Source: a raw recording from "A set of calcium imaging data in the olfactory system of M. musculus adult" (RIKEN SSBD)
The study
In vivo two-photon GCaMP imaging of sensory neurons, their axon terminals in olfactory bulb glomeruli, and mitral/tufted cells, comparing activity during nasal airflow and during odors at several dilutions.

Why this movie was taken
It is one trial of a concentration series (butyric acid, 'Hex' and blank trials) in a living, tracheotomized mouse. GCaMP3 (brighter when calcium rises) is in mitral/tufted cells; that these are dendrites in glomeruli is inferred. Odor: 'Hex' (hexanoic acid or hexanal) 1:8100, read from the file label. Artificial sniffing, one cycle per 0.6 s (inferred). Stimulus times are not recorded; onset near 55 s is inferred from sampled trials of the series, and offset is unknown. Both panels show the same 509 x 24 µm strip. Top: fluorescence (gray). Bottom: dF/F against the 48-53 s mean: black no change, red +30%, yellow +80%, white +150% or more, blue -25%, cyan -50%; 4 µm blur, detector offset not subtracted. Frames are 0.106 s apart, each the mean of 3 scans, covering 48.0-69.8 s of a 73 s recording. No motion or bleaching correction, so drift can mimic signal.

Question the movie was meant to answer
Does fluorescence in the strip change around the presumed odor period at this dilution, where, in which direction, and does it follow the sniff cycle?

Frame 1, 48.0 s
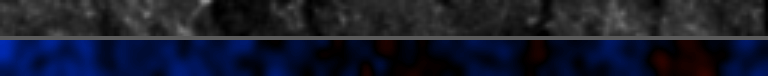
Mitral and tufted cells, the output neurons of the olfactory bulb, are being filmed between odors, while air drawn through the nose by artificial sniffing is probably their main rhythmic drive. Each cell typically sends an apical tuft into one glomerulus, where sensory axons sharing one odorant receptor release glutamate onto it, while periglomerular and other interneurons restrain both partners. Sensory neurons also respond to the mechanical force of airflow in other work, so these dendrites can carry a sniff-locked rhythm without odor. GCaMP3 reports the calcium that enters with depolarization and spiking, but its slow decay blunts a 0.6 s cycle.

In the strip, textured GCaMP3-bearing neuropil is broken by dim gaps, probably glomerular borders or blood vessels; at 509 µm it likely crosses several glomeruli. Calcium signal sits modestly below the pre-odor mean over much of the strip, most evenly toward one end, with a few small patches slightly above it near the other. This could be a trough of the sniff cycle, but noise or slight tissue movement would look similar, and one frame cannot separate them. The coming test is whether dilute 'Hex' excites, suppresses or retimes particular glomeruli against this airflow-driven baseline.

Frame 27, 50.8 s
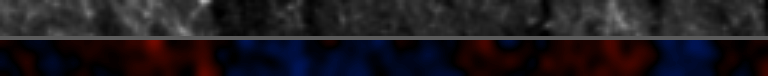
The mitral/tufted dendrites are cycling around their pre-odor calcium level about every 0.6 s, probably under airflow-driven input, with no lasting change yet. Calcium signal toward one end peaks at 48.2, 48.8, 49.5, 50.0 and 50.6 s and falls between, a swing of about 13 percentage points. The bright region toward the far end keeps the same pace. This matches the inferred sniff period, so sniff locking is very likely. The blank trial of the series shows the same rhythm in this interval, so it needs no odor.

The compartment beyond the last gap peaks about 0.2 s after its neighbors, at 48.4, 49.1, 49.6 and 50.1 s. Neighboring glomeruli are therefore probably driven with different timing, as expected if each receives its own receptor class. The tissue moves sideways by less than about 0.1 µm, too little to explain these swings, and the staggered timing argues against one shared pulsation, though small focus shifts remain possible. The cycle sets the baseline variability that an odor response must exceed.

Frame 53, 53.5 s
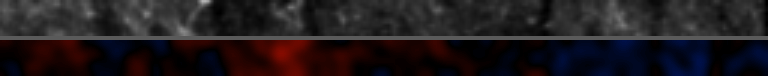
The mitral/tufted dendrites are still cycling around baseline, and each cycle now shows a repeatable spatial order. Calcium signal peaks first in the neuropil beside a dim gap (51.8, 52.4 and 53.0 s), about 0.1 s later in the bright region toward the far end (51.9, 52.5 and 53.1 s), and about 0.2 s after that in the compartment beyond the last gap (52.1, 52.6 and 53.3 s). The sequence recurs every 0.6 s, as expected if each inhalation drives it.

This lag explains why the compartment often looks opposite to its neighbors, low at 51.2 and 53.1 s but slightly high at 52.1 s. Glomeruli may differ in sniff phase through input timing and local inhibition. The blank trial of the series has the same order, so it reflects airflow or the local circuit rather than odor. Sideways tissue movement is too small to produce it, though slight focus changes may add to the swings. Nothing sustained suggests an odor response yet.

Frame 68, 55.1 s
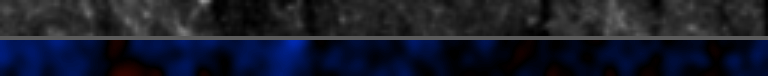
The mitral/tufted dendrites are still following a fast baseline rhythm, with no convincing odor response as the presumed onset is reached. Calcium signal is high in the neuropil toward one end and in the bright far region at 53.7 s, then drops in both by 54.0 s while parts of the middle stay slightly up. Broad lows near 53.9-54.0, 54.5-54.6 and 55.1 s are roughly one assumed cycle apart, which supports sniff locking. The compartment beyond the last gap stays low from 53.7 s to 54.2 s while its neighbors rise again, once more out of step.

The signal at the near end goes from clearly low to high and back to low between 54.6 and 55.1 s. A fall this quick, about 13 percentage points in 0.25 s, is fast for GCaMP3, so a small focus change timed to ventilation or pulse may contribute; no matching sideways shift of the tissue accompanies it. The dip at 55.1 s is no larger than the one at 54.6 s, so it is not evidence of odor-driven inhibition.

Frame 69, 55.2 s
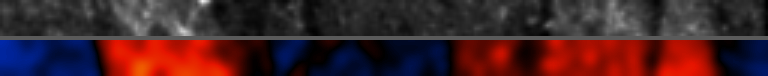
Mitral/tufted dendrites in selected glomeruli now appear to be excited together, the first change that clearly exceeds the baseline rhythm and probably the first sniff carrying 'Hex'. Within about 0.1 s, calcium signal goes from at or slightly below baseline to roughly 30% above it in the bright neuropil patch near one end, with a few spots higher, and to about 15-25% in several neighboring regions toward the other. The middle and both ends stay slightly low.

The active regions stop abruptly, some at dim gaps, as expected if glutamate from odor-activated sensory axons drives whole tufts in glomeruli whose receptors bind this odorant. Their near-simultaneous start fits one inhalation reaching them all. Bright features gain intensity without obviously moving, which argues against a tissue shift, although a focus change is not excluded. The low regions are about as low as in earlier troughs, so they do not show inhibition. Persistence or repetition with later sniffs would strengthen the case for odor.

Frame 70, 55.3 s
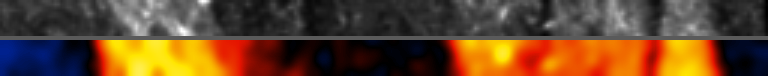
The excitation of the mitral/tufted tufts is building quickly in the same glomeruli, which makes an odor-driven response more likely than a baseline swing. In 0.1 s the calcium signal climbs from about 30% to roughly 50-90% above baseline in the bright patch and the far group of regions, while their outer borders barely move. Growth in place argues further against a sideways tissue shift.

GCaMP3 rises gradually, so part of this climb may be the indicator catching up with calcium that has already entered. Continued spiking is also likely, since in other work external tufted cells and glutamate shared among tufts amplify sensory input within a glomerulus.

The dim spot inside the far group, near baseline before, is now up about 25%; it may hold weaker or later dendrites, or collect light from active neighbors. The middle only returns to about baseline, and the near end stays slightly low, within earlier troughs, so inhibition is still not shown.

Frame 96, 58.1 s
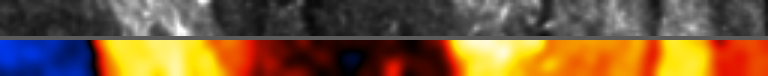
The mitral/tufted dendrites now hold a strong, glomerulus-specific excitation across several sniffs, which makes a 'Hex' response the best reading. Calcium signal in the bright patch and in the far region nearest the middle peaks together at about 140% or more near 56.0 s. The blank trial evokes only a weak rise in the patch, at most about 35%, and none in the far regions, so most of this response depends on the odor.

Each sniff adds a peak about every 0.6 s (56.0, 56.6, 57.2 and 57.8 s in the patch), so the dip at 58.1 s is mainly a trough between sniffs. Beneath it the far regions sag more than the patch, perhaps through receptor adaptation or feedback inhibition.

The far edge joins late, from slightly below baseline at 55.3 s to about 30% above by 55.7 s and 50-55% at 56.3-56.7 s. Its receptors may bind the odor more weakly, or early inhibition may delay its tufts. A small spot in the middle also rises, perhaps a single dendrite.

The near end stays about 10-20% below baseline and its sniff rhythm shrinks. The blank trial lacks this, which favors inhibition by interglomerular interneurons, known to suppress output neurons of neighboring glomeruli (PMC7304284), though a focus shift remains possible.

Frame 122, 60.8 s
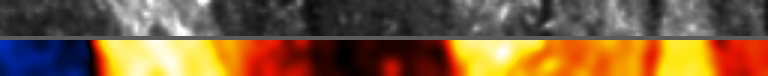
The mitral/tufted tufts hold their 'Hex' excitation as a slowly sagging plateau with a sniff rhythm on top, about five seconds after it began. The same glomeruli stay active: calcium signal in the bright patch peaks at 58.4, 58.9, 59.6, 60.1 and 60.8 s, falling by 30-40 percentage points between without nearing baseline; the low at 59.9 s is one of these troughs. The steady 0.6 s spacing means each inhalation very probably renews the drive before GCaMP3 decays.

The patch's peaks decline only slightly, from about 130% to 120%, and those of the far regions somewhat more. Adaptation of their inputs or inhibition that differs between glomeruli could explain this.

The weakly active flank beside the patch follows the same rhythm, rising to about 30% and falling near baseline; light from the patch may contribute. The near end stays below baseline by roughly 10-20%, with a rhythm less than half its pre-odor size. The blank trial shows neither, consistent with lasting inhibition.

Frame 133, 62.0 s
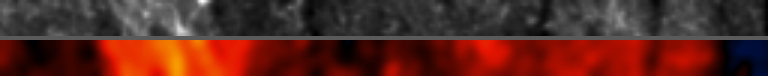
The mitral/tufted tufts are losing their 'Hex' excitation, probably because odor left the nose about six seconds after the response began, although adaptation or feedback inhibition could contribute. The blank trial also changes at 61.1 s, when its far region recovers from a mild suppression, so delivery probably ended near then. Calcium signal in the far group and the compartment beyond the last gap falls first, roughly halving by 61.2 s. The bright patch dips at 61.1 s, rebounds to about 110% at 61.3 s, then drops to 40-60% by 62.0 s, when the other active glomeruli are only about 20-25% above baseline. The patch may have more sensitive receptors that still respond to residual odor, or slower calcium clearance.

No comparable rebound follows in the patch by 62.0 s, consistent with sniffs losing odor.

The near end swings toward baseline at 61.3 s, falls again, then slightly exceeds baseline at 62.0 s. Its 16-point rise in 0.2 s is close to an ordinary sniff swing there, so this is probably a sniff peak on top of release from inhibition, though one peak cannot show lasting recovery.

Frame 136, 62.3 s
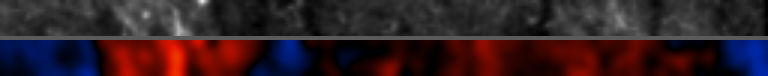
The mitral/tufted tufts are continuing to lose their 'Hex' excitation, with calcium signal in the bright patch falling smoothly from about 40-60% above baseline to roughly 20% within 0.3 s. The far group and the compartment beyond the last gap fall from 20-25% to about 10% or less. This pace is plausible for GCaMP3 decaying after spiking slows, and no strong inhalation boost appears. A narrow, probably dendritic process in the patch stays highest, perhaps because it began highest or clears calcium more slowly.

The weakly responding regions fall as well: the near end and the stretch beside the patch's flank slip to about 6% below baseline and the far edge to about 12% below. Counting from 55.2 s, this is late in a sniff, so a shared trough of airflow drive is probably superimposed on the odor decay. The near end's dip is no deeper than its pre-odor troughs and much shallower than during the odor, so it fits a return to the ordinary airflow rhythm, with release from inhibition a likely reason.

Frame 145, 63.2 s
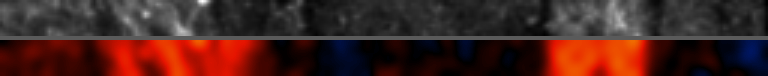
Two glomeruli's mitral/tufted tufts are re-excited in discrete pulses while the rest of the 'Hex' response fades. In the bright far region between two gaps, calcium signal jumps from about 10% to 30-35% above baseline by 62.6 s, sinks to about 15% by 63.0 s, then jumps to about 40% at 63.2 s. Fast rise, slower decay and 0.6 s spacing strongly suggest sniff-locked bursts; the sharp borders and lack of a comparable rise beyond the last gap argue against movement. The blank trial shows a smaller rebound here, to about 15%, after a mild suppression, so rebound from inhibition is a plausible part. Incomplete odor clearance, which gives small post-odor transients in other work (PMC6597857), could add to it, as could renewed airflow drive.

The bright patch falls below 10% at 62.9 s and then rises to about 28% at 63.2 s, so it is being driven at the same moments. The near end also peaks then, about 10% above baseline at both 62.6 and 63.2 s, and its full sniff swing has returned. Its suppression has therefore probably ended.

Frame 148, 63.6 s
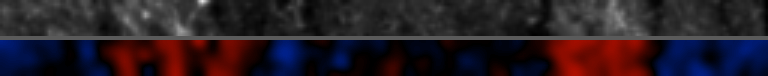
The re-excited mitral/tufted tufts are now between pulses, their calcium clearing after the last burst. In the bright far region, calcium signal falls steadily from about 40% above baseline to about 16%, more than halving in 0.4 s, a plausible pace for GCaMP3 once spiking pauses. It ends near the level seen at 63.0 s, one assumed sniff earlier, so the region again completes a rise and fall in about 0.6 s. That strengthens sniff locking, and the unchanged trough means its residual excitation did not fade over this cycle.

The bright patch falls in step, from about 28% to 10%. Its thin, probably dendritic processes stay elevated while neuropil between them nears baseline, so the remaining calcium is probably in those dendrites rather than spread across the glomerulus.

The near end, the patch's flank and the compartment beyond the last gap slip about 4-8% below baseline, no deeper than earlier troughs. Reduced airflow drive between sniffs is the simpler explanation; new inhibition is not shown.

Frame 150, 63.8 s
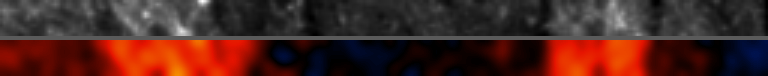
The mitral/tufted tufts fire another pulse on schedule, about 0.6 s after the bursts near 62.6 and 63.2 s, so the sniff cycle is very probably still driving them. Within 0.2 s, calcium signal climbs from about 16% to 35% above baseline in the bright far region, and from about 10% to 40% in the bright patch, more strongly than in the patch's last pulse. Steadily clearing odor should give shrinking pulses, so renewed airflow drive or rebound excitability now seems more likely, though recovery from adaptation with some odor left could also make pulses grow. The blank trial shows no such growth, so ordinary airflow alone is not enough.

In the patch, thin, probably dendritic processes and one spot lead at 63.7 s, and the neuropil between them fills in by 63.8 s. The compartment beyond the last gap is still below baseline at 63.7 s and only slightly above it by 63.8 s, while the middle barely changes. The near end rises to about 10% above baseline, again in step with the patch, as in its pre-odor rhythm.

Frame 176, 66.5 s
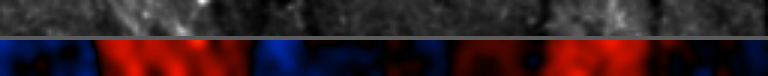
The mitral/tufted tufts keep firing sniff-paced pulses, and in the bright patch this late activity is growing rather than dying away. Calcium signal there sinks to about 16% above baseline at 64.1 and 64.7 s and peaks at 44% (64.4 s), 46% (65.0 s), 50% (65.6 s) and 50% (66.2 s). The 66.5 s level, about 20%, is also above the 64.7 s low. Simple clearance of odor would not predict this, so rebound excitability, recovery from adaptation or renewed sensory drive is more likely. In the blank trial the patch stays at its pre-odor level over this interval.

The bright far region pulses to about 41-46%, only slightly above its 63.8 s peak, and peaks about 0.05 s after the patch in most cycles. The same small lead was present before the odor, so it probably reflects the timing of each glomerulus's airflow input. Successive peaks 0.6 s apart leave little doubt about sniff locking.

The stretch just before the far region joins weakly, by 10-15%. The compartment beyond the last gap begins to pulse too, to about 10%. The near end swings around or slightly above baseline, so no lasting inhibition remains evident there.

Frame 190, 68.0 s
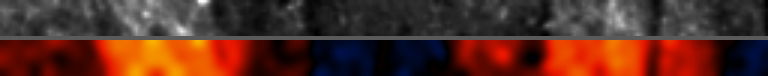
The mitral/tufted tufts keep pulsing with the sniff cycle, and the late activity now spreads to a weaker compartment. In the bright patch, calcium signal peaks at about 50% above baseline at 66.8, 67.4 and 68.0 s, with lows near 20% between. These peaks are no longer growing, so the late activity has reached a steady level.

The patch peaks about 0.05 s before the far region in each cycle, and at 67.3 s it has climbed further, through earlier sensory input or weaker inhibition.

The compartment beyond the last gap reaches about 15% at 66.8 and 67.5 s, returns to baseline and then jumps to about 23% at 68.0 s. It now peaks within 0.1 s of the patch, whereas before the odor it trailed by about 0.2 s, a delay that the blank trial keeps at this time. Stronger shared airflow would not easily retime it, so a new drive, such as residual odor input or reduced inhibition, more likely adds to its own slower rhythm. Its spots brighten in place and the middle stays slightly low, which argues against a strip-wide artifact.

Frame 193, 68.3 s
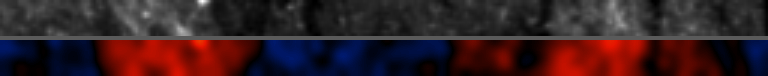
The mitral/tufted tufts are between pulses again, and the order of decline fits the patch leading the far region. By 68.1 s calcium signal in the bright patch has already slipped from its peak, while the far region and the compartment beyond the last gap hold theirs; all three then fall together. By 68.3 s the patch has dropped from about 50% to 20% above baseline, the far region from about 40% to 20%, and the compartment from about 25% to 10%.

The patch and far region stop near their earlier late troughs, so some excitation still carries over between sniffs, through incomplete GCaMP3 clearance or continued firing. The compartment's fall is gradual, with its spots dimming in place and its level staying above baseline, so its late pulse behaves like calcium clearing.

The near end and the patch's flank swing from about 5-10% above to 3-6% below baseline. Weaker airflow drive between sniffs explains that; it is no deeper than earlier troughs, so new inhibition is not shown.

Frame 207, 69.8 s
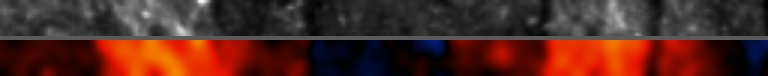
The mitral/tufted tufts go on pulsing with the sniff cycle to the end of the movie, about 14 s after the 'Hex' response began. Calcium signal in the bright patch and far region peaks near 68.6, 69.2 and 69.8 s, consistent with 0.6 s sniffs. At 69.1 s the patch is already at about 36% above baseline while the far region has barely left its low, so the patch still leads slightly.

These pulses span about 25 percentage points, twice the pre-odor swings, and neither glomerulus reaches baseline between them. The blank trial at this time shows only the pre-odor rhythm around baseline, so ordinary airflow drive alone is insufficient; lingering odor or heightened excitability probably adds to it. The far region drops from 38% to 13% between 69.3 and 69.6 s, faster than the halving in about 0.4 s seen as the odor response ended. The pre-odor reference already contains airflow-driven calcium, which can make a fall look steeper, and a focus shift cannot be excluded.

Overall, the strip shows selective, sustained excitation followed by sniff-paced late activity that the blank lacks, while the near end was probably inhibited during the odor only.

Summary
Mitral and tufted cells extend tufts into glomeruli, where sensory axons sharing one receptor excite them and interneurons restrain them. From 48.0 to 55.1 s, their calcium signal cycled around baseline every 0.6 s, very probably paced by airflow, in a fixed order across the strip. At 55.2 s the bright patch and the far regions, including the compartment beyond the last gap, rose together by about 15-30%, then kept building within the same borders, as expected if 'Hex' activated only certain receptor classes. The patch and the nearest far region both peaked near 56.0 s at about 140% or more; only the far edge joined later, reaching 50-55%. Excitation then sagged under a 0.6 s rhythm until about 60.8 s, least in the patch, and fell through 62.3 s, probably as odor left, though adaptation or inhibition could contribute. From 62.6 s, the patch and bright far region pulsed about every 0.6 s, with the patch's pulses growing until 65.6 s, and the compartment joined progressively. Activity remained above baseline in both main regions at 69.8 s.

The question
Yes, within the limits of inferred stimulus times. Fluorescence clearly rises around the presumed odor period, in the bright patch and the far regions (55.2-60.8 s), while much of the middle changes little. The blank trial shows only a weak rise in the patch, averaging 17% against 117%, and none in the far regions, so most of the rise depends on 'Hex'. The dominant direction is up. The near end stayed about 10-20% low from 55.6 to 61.1 s and its sniff swing shrank from 13 to 5 percentage points; this recurs with 'Hex' at 1:2700 and not in the blank, which favors odor-linked inhibition over drift, although focus change is not fully excluded. The signal follows the sniff cycle before, during and after the odor period, with a 0.60 s period, assuming the inferred sniff rate is right. The blank has the same baseline rhythm. Sideways movement is under 0.1 µm and cannot explain it.

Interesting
1. Late pulses outlast the main response: the patch's peaks regrew from about 20% at 62.6 s to 50% at 65.6 s and stayed there. The blank shows no lasting counterpart. With 'Hex' at 1:2700 the patch and the compartment beyond the last gap pulse late, but the bright far region stays near baseline, so the pattern varies between these trials. Residual odor with recovery from adaptation, or heightened excitability, could cause it. The regrowth is certain, its cause is not. An odor-concentration sensor and interrupted sniffing would separate these.

2. The compartment beyond the last gap is retimed. Before the odor its peaks trailed the patch by about 0.2 s; from 62.6 s they trailed by about 0.06 s, while in the blank the 0.2 s delay persisted. The patch's 0.05 s lead over the bright far region, by contrast, is present before and after the odor and in the blank. New sensory drive or reduced inhibition could shift the compartment's phase; confidence is moderate. A recorded sniff signal, imaging of sensory axon terminals, and local GABA receptor block would test it.

3. Suppression appears in different places. The near end is low only with 'Hex', while in the blank the bright far region falls by about 11% from 55.8 to 61.0 s and then rebounds to about 17%. The valve or air change alone may therefore recruit inhibition, and rebound may help start the far region's late pulses. Confidence is moderate to low with one blank trial opened. Repeated blanks, a calcium-insensitive reference and imaging of periglomerular and short-axon cells would test this.

